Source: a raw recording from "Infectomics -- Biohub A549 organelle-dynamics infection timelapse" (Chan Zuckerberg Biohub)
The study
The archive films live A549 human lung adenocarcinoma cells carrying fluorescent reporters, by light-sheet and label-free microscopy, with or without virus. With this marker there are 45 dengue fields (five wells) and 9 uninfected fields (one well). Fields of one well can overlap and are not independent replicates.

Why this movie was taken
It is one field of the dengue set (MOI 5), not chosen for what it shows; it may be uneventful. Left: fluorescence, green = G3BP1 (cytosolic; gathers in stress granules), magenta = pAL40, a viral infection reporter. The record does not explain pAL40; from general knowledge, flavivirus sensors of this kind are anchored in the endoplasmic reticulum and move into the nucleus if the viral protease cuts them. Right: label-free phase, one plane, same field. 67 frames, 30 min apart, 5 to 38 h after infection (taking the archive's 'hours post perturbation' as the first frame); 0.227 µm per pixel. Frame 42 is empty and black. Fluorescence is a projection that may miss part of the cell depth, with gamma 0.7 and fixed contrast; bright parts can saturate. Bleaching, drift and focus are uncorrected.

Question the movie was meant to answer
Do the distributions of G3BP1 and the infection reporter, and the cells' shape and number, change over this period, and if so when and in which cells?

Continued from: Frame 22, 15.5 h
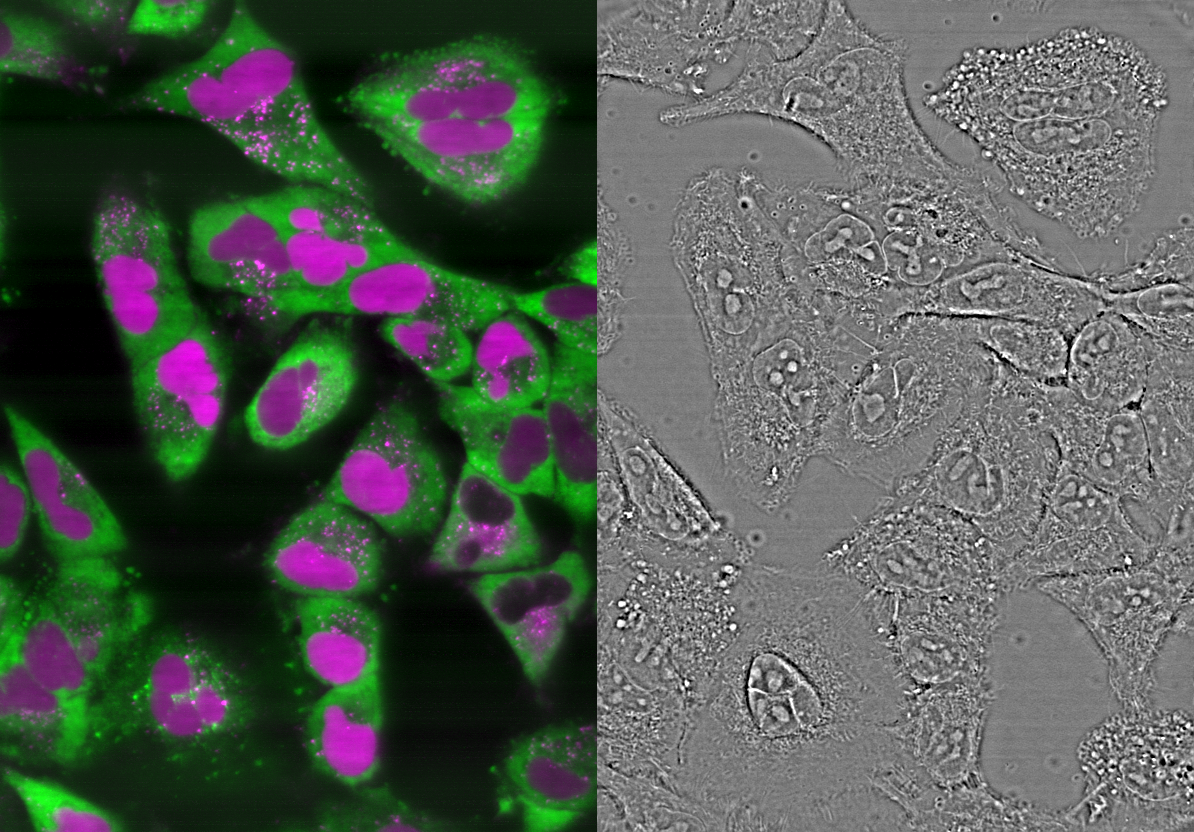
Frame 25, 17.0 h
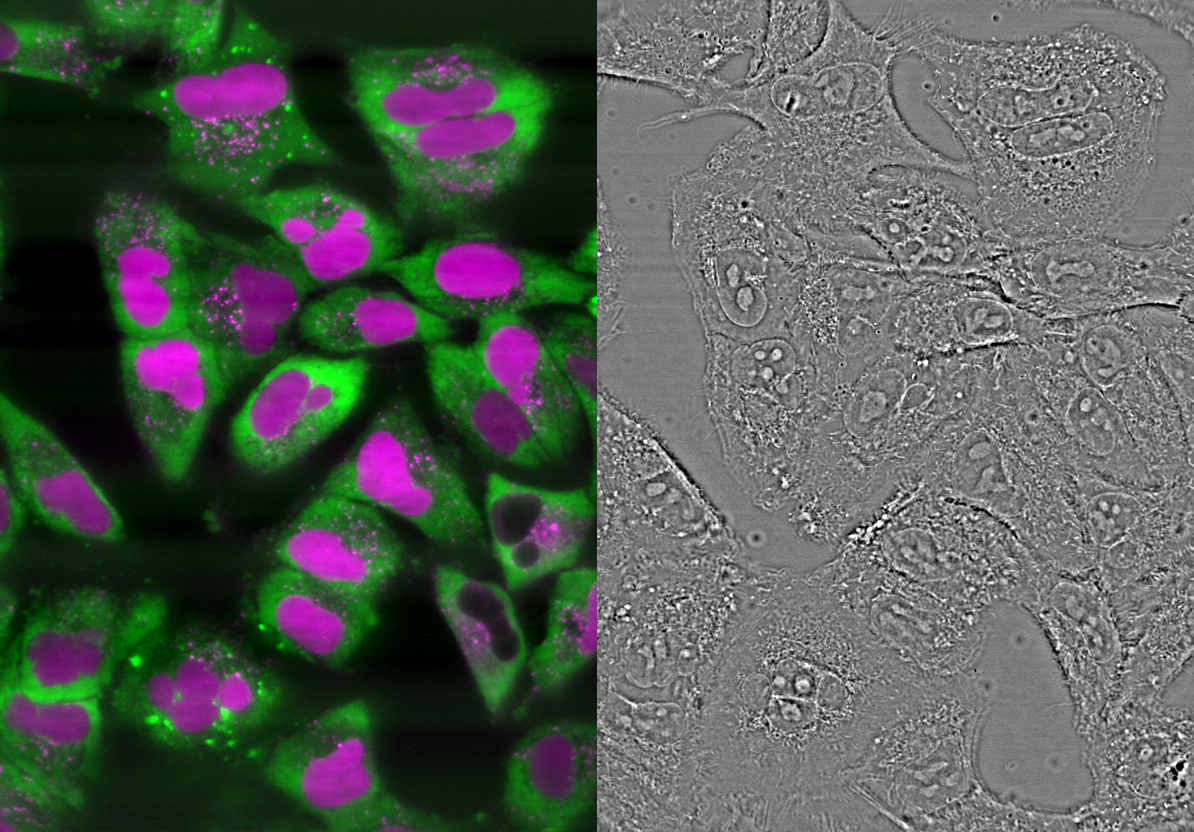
G3BP1 may now be condensing in a few reporter-positive cells, the best stress-granule candidates so far. In the broadly spread, multinucleate cell at the lower left, small G3BP1 foci already present at 15.5 h become larger and brighter by 17.0 h, mostly around its perinuclear region. The upper cell with the lobed nucleus gains peripheral foci at 16.5 h that remain at 17.0 h, and a few edge the lower cell of the central stacked pair. Stalled translation during infection could drive this, but debris or surface blebs could look similar, and most equally pAL40-positive cells keep G3BP1 diffuse.

Nuclear pAL40 is retained in positive cells and rises in the multinucleate cell and, modestly, in the micronucleated one. The central dark daughters still exclude it, with reporter gathered beside their nuclei, so protease activity remains undetected there.

No cell clearly divides. The bottom daughters move apart and spread, and the big blebbing pair flattens with fewer rim blebs, so positive cells remain attached and motile. A thin G3BP1-poor line now runs between the pair's nuclei, which suggests a boundary between two cells.

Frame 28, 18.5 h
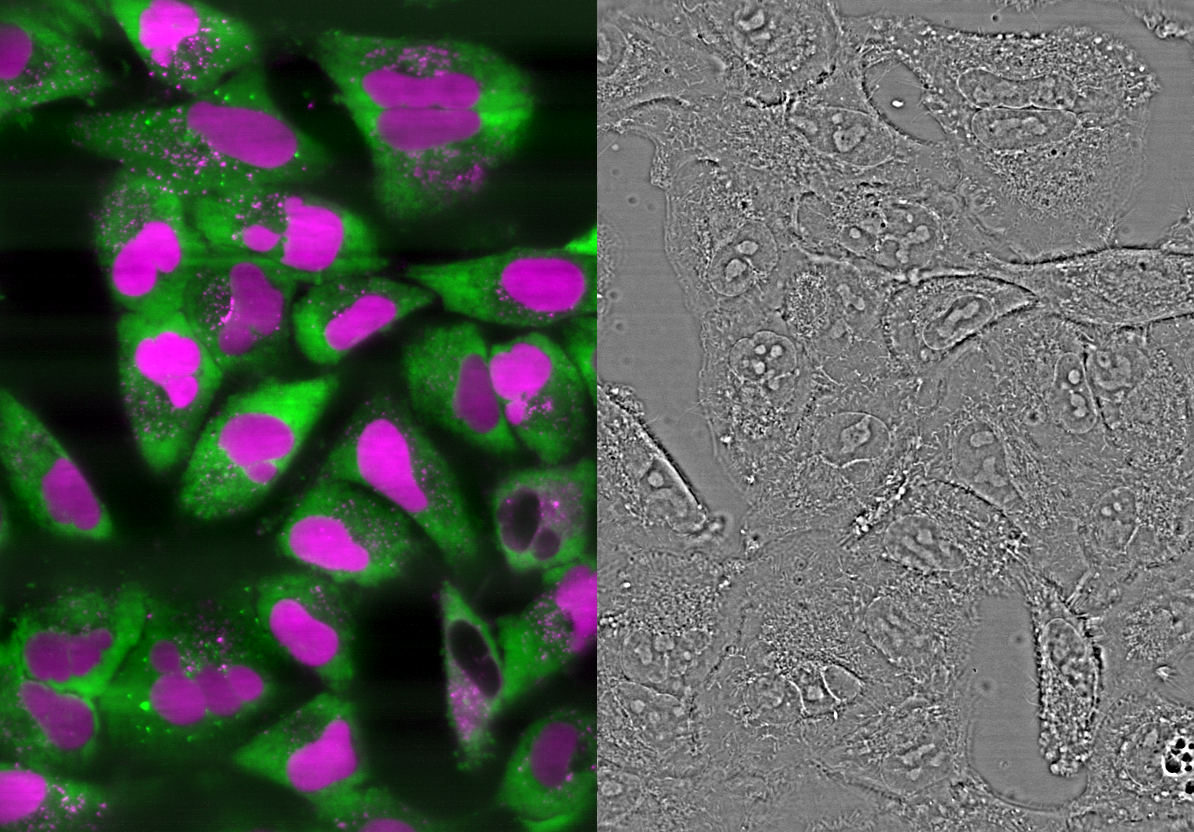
The strongest stress-granule candidates coarsen and then largely dissolve. In the lower-left multinucleate cell, the G3BP1 foci enlarge into a few bright bodies by 17.5 h, the largest about 3 µm across, persist at 18.0 h and have mostly gone by 18.5 h. Many lie around its nuclei, within its thin, broad cytoplasm, which fits reversible condensation and fusion. Others around its left neighbours lie at or beyond the cell margins, where surface blebs or shed cytoplasm are as likely. The upper cell keeps only a few small peripheral foci, and G3BP1 stays diffuse in most pAL40-positive cells.

Nuclear pAL40 persists in those cells. It dims somewhat in the upper and lower-left cells, perhaps because they flatten, so this is not clear evidence of less cleavage. The central dark daughters still exclude it; one narrows and sweeps its reporter behind its nuclei while migrating, showing that contraction alone does not move reporter inside.

The central stacked pair separates. No cell clearly divides or dies, so infected-looking cells remain attached and motile.

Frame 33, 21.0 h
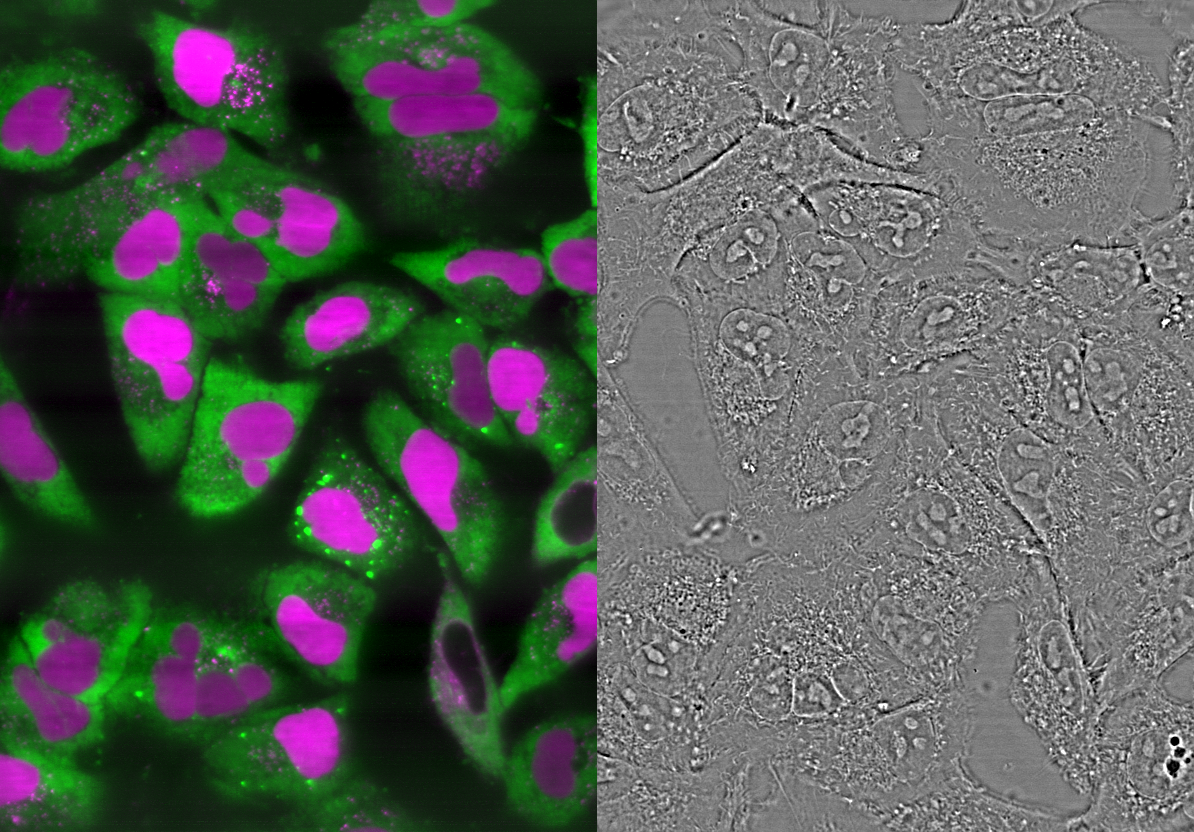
G3BP1 now condenses into convincing stress granules in some pAL40-positive cells. In the upper cell of the former central stacked pair, G3BP1 is diffuse through 19.5 h, gathers into bright bodies beside the nucleus by 20.0 h and surrounds it with about 25 granules by 21.0 h. The granules lie inside the spread cell, making blebs unlikely here. The G3BP1 between them does not measurably fall, so probably only part of the soluble pool condenses. Viral RNA sensed by PKR could be stalling translation, but that is a guess. The neighbouring pair at the right gains smaller foci from 19.5 h that remain at 21.0 h. Most positive cells, and the dark daughters, keep G3BP1 diffuse, so protease activity alone does not predict granules.

A reporter-positive right-edge cell rounds at 19.0 h, disperses pAL40 and yields two daughters by 19.5 h, whose nuclei refill as they spread. Infected-looking cells therefore still divide. More than nine in ten measured nuclei now hold more pAL40 than their cytoplasm.

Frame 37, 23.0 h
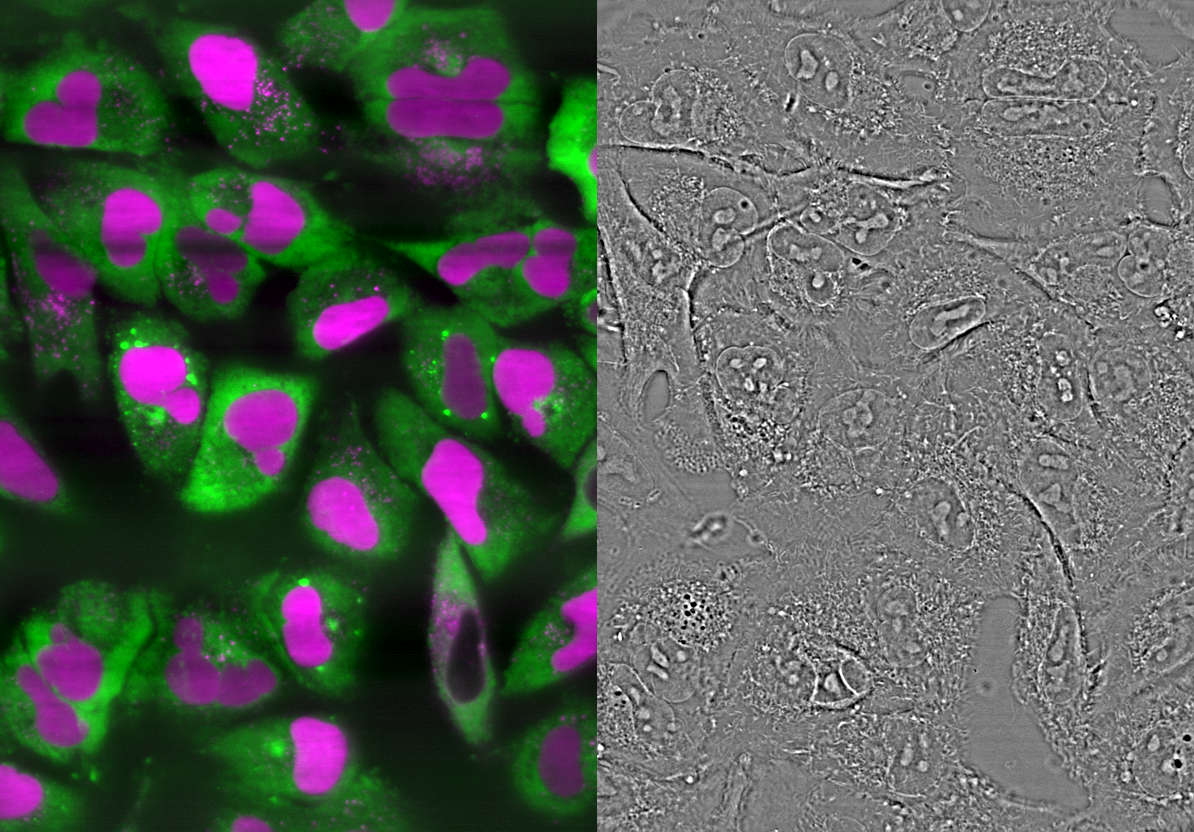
Stress granules prove reversible, and they form at different times in different cells. In the upper cell of the former stacked pair, the G3BP1 granules fall to about half by 21.5 h and are almost gone by 22.5 h, leaving G3BP1 diffuse while nuclear pAL40 stays strong. The lobed-nucleus cell at the foot of the upper cluster stays diffuse through 22.0 h, then abruptly forms many granules around its nucleus by 22.5 h, which partly remain at 23.0 h. The micronucleated cell between these two keeps G3BP1 diffuse. The pair's lower cell gains brighter foci from 21.5 h, and the right-hand pair keeps a few throughout. An episode can thus last only about two hours.

In hepatitis C infection, PKR activation promotes granules while GADD34 and PP1 dephosphorylate eIF2α and oppose them (PMC6513825); similar opposing control is possible here, though this movie shows no repeat cycle yet.

The spindle-shaped dark daughter still excludes pAL40. A weakly positive cell probably migrates leftward past the upper cluster, and no cell clearly divides or dies.

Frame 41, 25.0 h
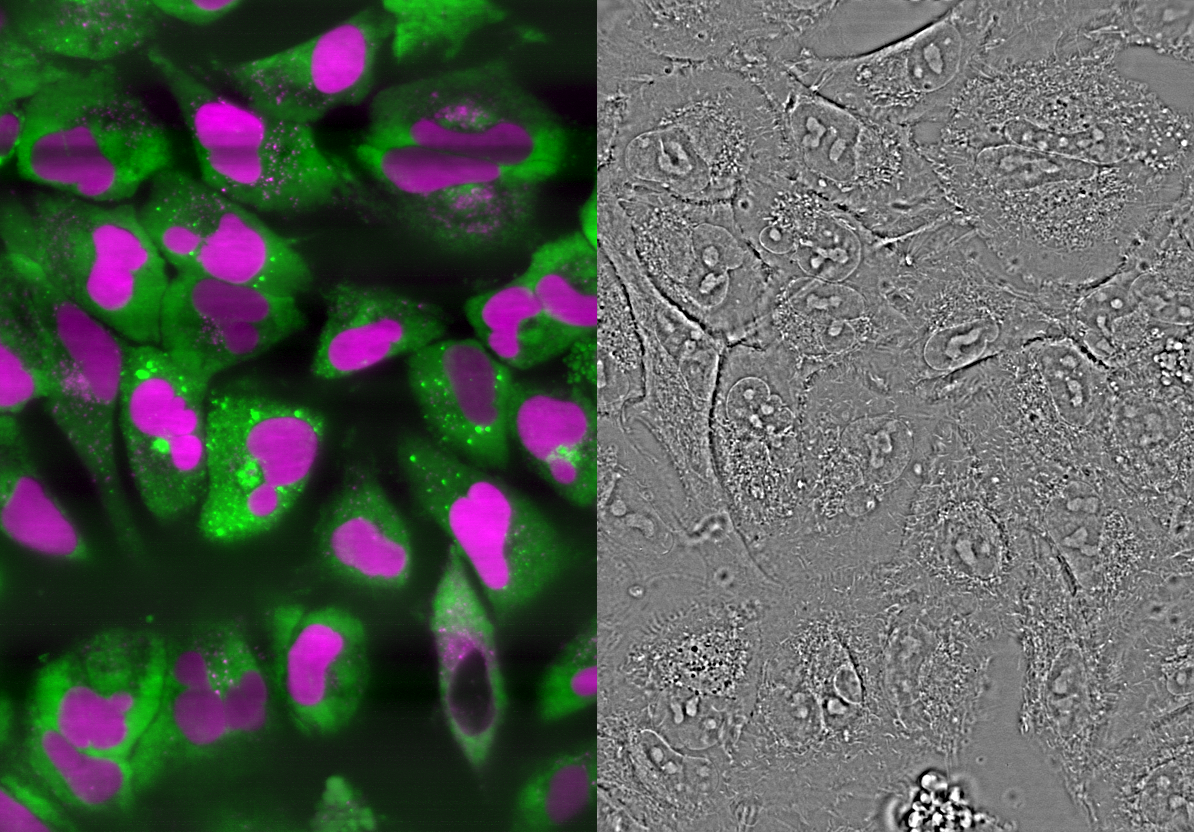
G3BP1 condenses for the first time in the micronucleated cell, which had stayed diffuse while its neighbours formed and lost granules. It is diffuse through 24.0 h, becomes studded with many small granules by 24.5 h and has larger clusters beside the nucleus by 25.0 h, as if small granules fuse. Abrupt translation arrest, perhaps through PKR, would produce this. Timing remains cell-autonomous: the lobed-nucleus cell on its left keeps its granules, the upper cell of the former stacked pair on its right stays diffuse, the large-nucleus cell above the spindle-shaped daughter forms scattered ones abruptly at 24.5 h and has fewer by 25.0 h, and the stacked pair's lower cell, left of that daughter, loses its foci.

The bottom cell probably dies, the first likely death here. It is spread with a strongly pAL40-positive nucleus at 24.5 h; at 25.0 h a cluster of rounded blebs occupies its place, faint in G3BP1 and without clear pAL40, which fits apoptosis with detachment, though it may partly lie outside the imaged depth. The spindle-shaped daughter still excludes pAL40.

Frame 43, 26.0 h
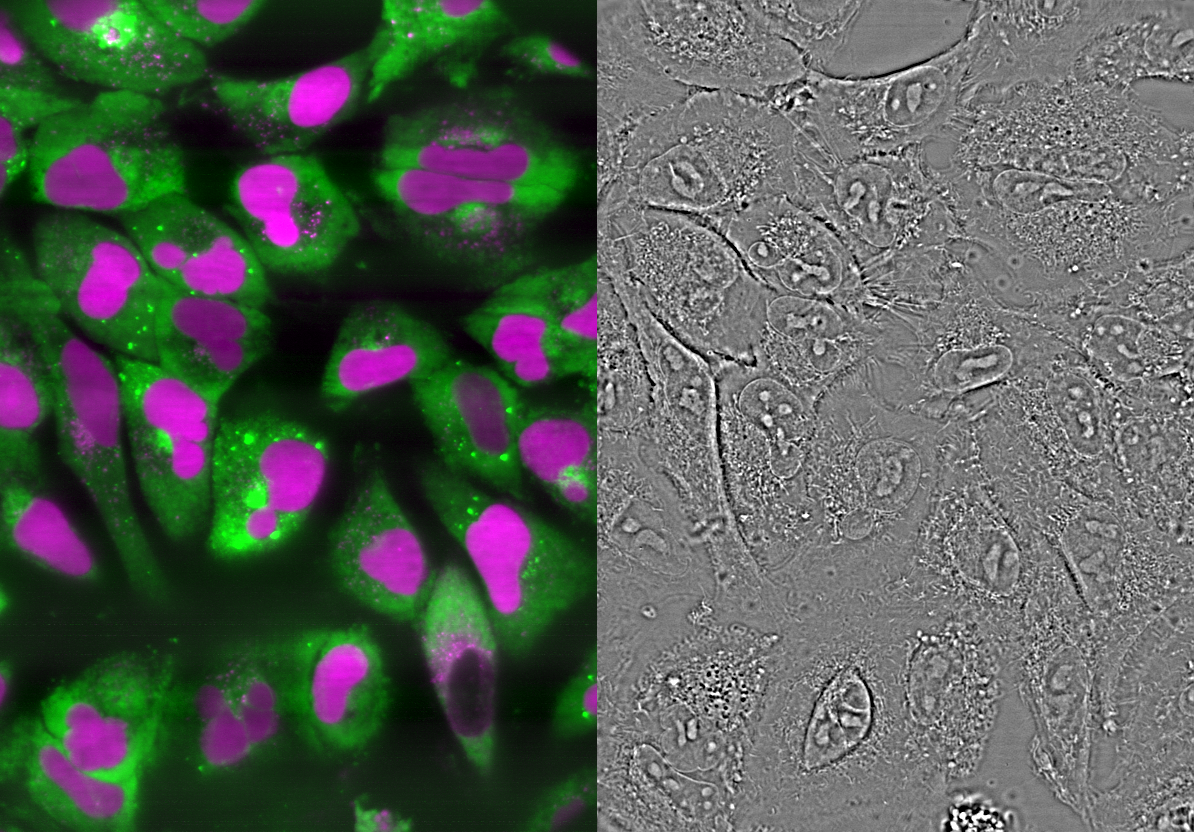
Stress granules in neighbouring pAL40-positive cells now move in different directions. In the micronucleated cell, the many small G3BP1 granules give way to fewer, and one large perinuclear body becomes more compact, which fits coarsening by fusion, although some small ones may simply dissolve. Its left neighbour loses nearly all of its granules, leaving diffuse G3BP1 and a soft patch beside its lobed nucleus, as expected if translation is recovering there. The weakly positive cell at the right keeps scattered foci, and the upper cell of the former stacked pair stays diffuse. Nuclear pAL40 persists in all of them, so granule state still does not follow reporter level.

The upper cell with the lobed nucleus draws in its spread cytoplasm, gathering its pAL40 puncta into the nuclear concavity. Its nucleus stays intact, so this is a migratory shape change, not mitosis.

The blebbed remains at the bottom contain a small pAL40 patch, which supports their origin from the lost positive cell. The spindle-shaped daughter still largely excludes pAL40.

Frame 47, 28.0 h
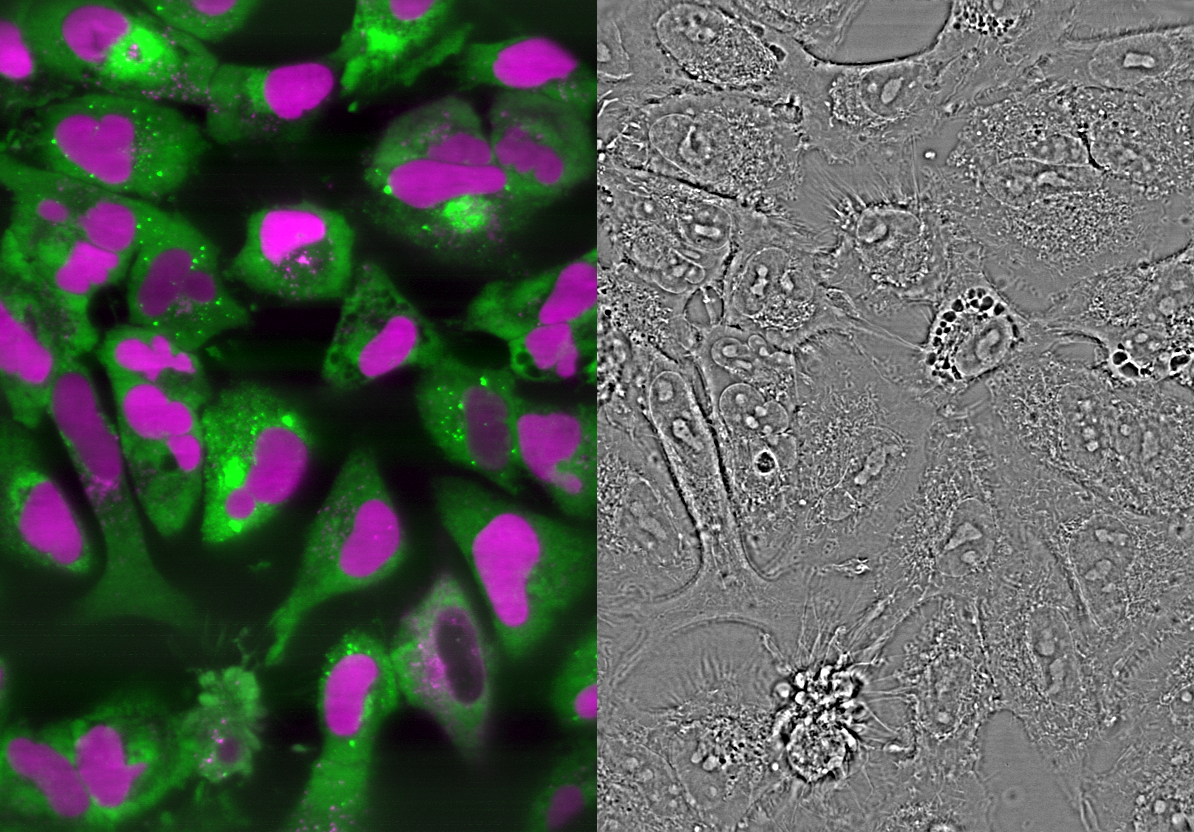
Two pAL40-positive cells divide, and one of these divisions shows that the big paired-nuclei body is two apposed cells. Only its upper cell rounds, with a metaphase plate and dispersed reporter at 26.5 and 27.0 h; it yields two daughters by 27.5 h while the lower nucleus stays intact, whereas nuclei sharing one cytoplasm would be expected to enter mitosis together. The lower cell then gains small G3BP1 foci and a large body beside its nucleus. The left cell of the upper cluster carries G3BP1 foci at 26.0 h and loses them as it rounds at 26.5 h, as is known for stress granules in mitosis; its daughters' nuclei refill by 27.0 h.

Granules appear abruptly by 27.5 h in the cluster's uppermost cell, thinning slightly by 28.0 h, and in the dimmer cell below; the micronucleated cell keeps its large body.

Vacuolation also emerges. The central triangular cell and a right-hand neighbour hold vacuoles that exclude G3BP1 by 27.5 h and are packed with them by 28.0 h, perhaps swollen ER or endosomes. The lower weakly positive cell suddenly shrinks and blebs at 28.0 h, losing most nuclear pAL40, and probably is dying. The spindle-shaped daughter broadens but still largely excludes pAL40.

